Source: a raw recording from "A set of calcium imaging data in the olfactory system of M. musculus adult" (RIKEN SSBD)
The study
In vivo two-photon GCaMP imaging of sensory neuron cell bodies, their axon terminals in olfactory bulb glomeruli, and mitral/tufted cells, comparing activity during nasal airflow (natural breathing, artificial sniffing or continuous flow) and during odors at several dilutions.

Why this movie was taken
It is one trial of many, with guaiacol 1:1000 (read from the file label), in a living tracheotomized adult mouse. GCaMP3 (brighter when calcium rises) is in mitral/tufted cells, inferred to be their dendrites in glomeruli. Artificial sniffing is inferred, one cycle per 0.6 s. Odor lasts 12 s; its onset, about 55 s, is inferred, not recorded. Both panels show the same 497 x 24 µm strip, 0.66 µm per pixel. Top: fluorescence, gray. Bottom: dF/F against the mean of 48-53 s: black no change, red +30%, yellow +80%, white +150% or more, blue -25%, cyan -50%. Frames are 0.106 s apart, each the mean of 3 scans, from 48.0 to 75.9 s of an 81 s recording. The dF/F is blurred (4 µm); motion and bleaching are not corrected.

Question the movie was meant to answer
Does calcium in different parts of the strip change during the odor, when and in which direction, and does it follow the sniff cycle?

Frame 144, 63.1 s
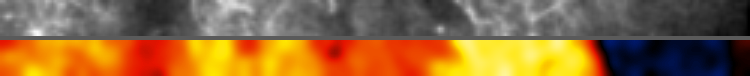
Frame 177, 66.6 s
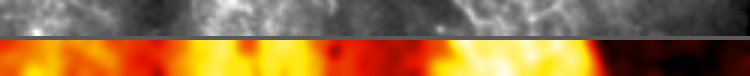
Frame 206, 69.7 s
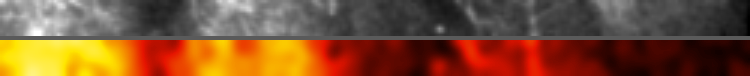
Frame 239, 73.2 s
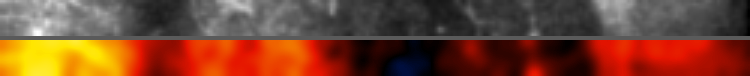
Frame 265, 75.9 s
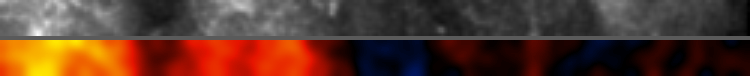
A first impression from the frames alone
One domain reverses its sniff phase after odor and joins the opposite-phase group. Seen: before and during odor the first responder is nearly in step with the bright end domain. From about 71.9 s it dips when the end domain peaks (71.9, 72.5, 73.1 s), and later its own peaks fall about half a cycle away. The far-end tufts already ran opposite to the strong responders late in the odor and still run opposite to the end domain, so the first responder appears to move from one phase group to the other. Known: clean-air inhalation can suppress some mitral/tufted cells. Inference: the net sign of the sniff may depend on the cells' depolarization, because inhibition becomes visible only from a raised level, or excitation may now arrive late.

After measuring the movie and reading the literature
After odor, one glomerulus reverses its sniff rhythm
In one mouse, a patch of the olfactory bulb the size of a glomerulus brightens in step with a sniff-following neighbour before and during an odor, but for more than five seconds after the odor, until the clip ends, it dims when that neighbour brightens, in all four trials examined.

Three things should come first. The cause could not be tested, the probable source paper could not be read, and everything here comes from one field with one odor, presumably in one animal.

The bright end domain rises and falls at 1.67 Hz throughout and serves as a sniff clock, because no sniff trace is recorded. Before odor the first strong responder follows it weakly and nearly in step (lag +0.04 cycle), and during odor strongly (+0.02). At the end of the odor response its calcium dips, rebounds to 2.3 times baseline and decays. During that decay it runs nearly opposite to the clock (-0.43 to -0.46 cycle). Over four trials it was in step in 42/42 cycles before odor and 68/68 during, and opposite in 34/34 after. All 15 subregions reverse in every trial. The clock does not flip. Only one of two strong responders reverses; the other stays weakly in step in 33/34 cycles.

In-plane motion, brightness gradients, saturation, surround light and detrending do not explain it. An in-step ripple injected onto the same decay is recovered in step in 34/34 cycles; with no ripple the signs are mixed, leaning negative (22/34), so the fitted phase matters more than the cycle count. Averaging three scans and blurring could not reverse one domain alone. Axial motion is untested.

The first reader was right about the reversal. It starts nearer 70 s than 71.9 s, and lasts 5.6-7.2 s, to the end of the scored clip. The far-end tufts also change sign, but during odor (38/42 cycles in step before, 1/36 late in odor), and end about 0.1 s apart from the first responder.

The interpretation is partly supported. Net suppression by clean-air sniffs on cells that stay active fits best: such suppression is published and easier to detect from a high baseline (PMC6597857). Against the idea that raised calcium sets the sign, the domain is in step during odor at a still higher level, and afterwards the opposite ripple grows while calcium falls. Altered sensory input is a serious rival, since suppression usually accompanies reduced glutamate input (PMC8059884). A swap between intermingled cell types is possible; delayed excitation cannot be excluded at one sniff rate.

What is left as new is a single domain whose sniff response changes sign after odor. In ten searches and the passages read I did not find this, but the file name suggests these trials were plotted in the source paper, so the novelty is provisional.

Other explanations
1. Altered sensory input (28%): clean air washes out odor that recovers between sniffs, or sensory neurons are inhibited or late. For: fits a fading after-response; PMC8059884 finds suppression nearly always accompanied by reduced glutamate input. Against: dip then rebound is not simple washout; the second responder does not reverse; tufts are opposite while odor still arrives. Not excluded.
2. Swap of cell types in one glomerulus (18%): in-step cells stop, opposite-phase cells continue. For: mitral and tufted cells lock differently (PMC7378796). Weakly against: matching ripple maps (-0.85) and 15/15 subregions, but the display is smoothed and dendrites intermingle.
3. Excitation delayed by nearly half a cycle (7%): not separable from suppression at one sniff rate. The pass through zero amplitude favors a sign change or a swap.
4. Artefact (2%). Detrending: an in-step ripple of equal size injected onto the same decay is recovered in step in 34/34 cycles; with the ripple removed the sign is mixed, 22/34 negative, so single-cycle signs lean slightly negative by chance, and the fitted phase is the stronger evidence. In-plane motion: FR ripple unchanged after regressing shifts (0.0708 to 0.0709; others within 0.001). It does not follow brightness gradients (r = -0.004 and 0.08). Saturation under 0.3% of FR pixels. Axial motion is untested. Three-scan averaging (0.106 s, limit 4.7 Hz) does not alias 1.67 Hz; blur, 8-bit scaling, the assumed gamma and unsubtracted offset can alter amplitude but not reverse one domain while its neighbours hold phase. The excerpt hides the return to normal.

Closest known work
Nearest, PMC6597857 (opened by keyword): artificial inhalation with calcium imaging of mitral and superficial tufted cells. Same: phasic suppression by clean-air inhalation; detection depends on baseline activity. Differs: no cell or glomerulus is reported, in passages read, to change from sniff-excited to sniff-suppressed after odor. Left as new: that within-glomerulus reversal after odor.
PMC8059884 (opened by keyword): suppression, tonic rises and slow decay after offset in glomerular glutamate. No post-odor reversal in passages read; attributes suppression mostly to reduced input.
PMC7378796 (opened by keyword): different sniff-locking of mitral and tufted cells, phase shifts during odor, not reversal after it.
PMC5179112 (opened by keyword): respiration-driven inhibition gates mitral/tufted responses; no after-odor reversal in passages read.
PMC3610170 (opened by keyword): apparent offset responses from sniff bursts, which a fixed sniff rate rules out here.
PMC6397952 (not opened; abstract opening): ON/OFF-like responses to concentration change.
Iwata 2017 and Patterson 2013: not accessible; leads only.

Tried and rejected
Rejected: ripple off the sniff frequency; drift shared by all domains; a shifting reference; in-plane motion; saturation; detrending artefact; light from the surround; one-trial accident; raised calcium alone. The middle domain is mixed after odor (17/34 in step) and often opposite late in odor (29/36), so it is not counted as a reversal. Corrections to my own first version: 'seven seconds' was too long; pre-odor moving-average fits in checks, and the pre-odor map, were touched by odor onset, so checks are used. Second-responder motion terms were collinear with its gradient and are not used.

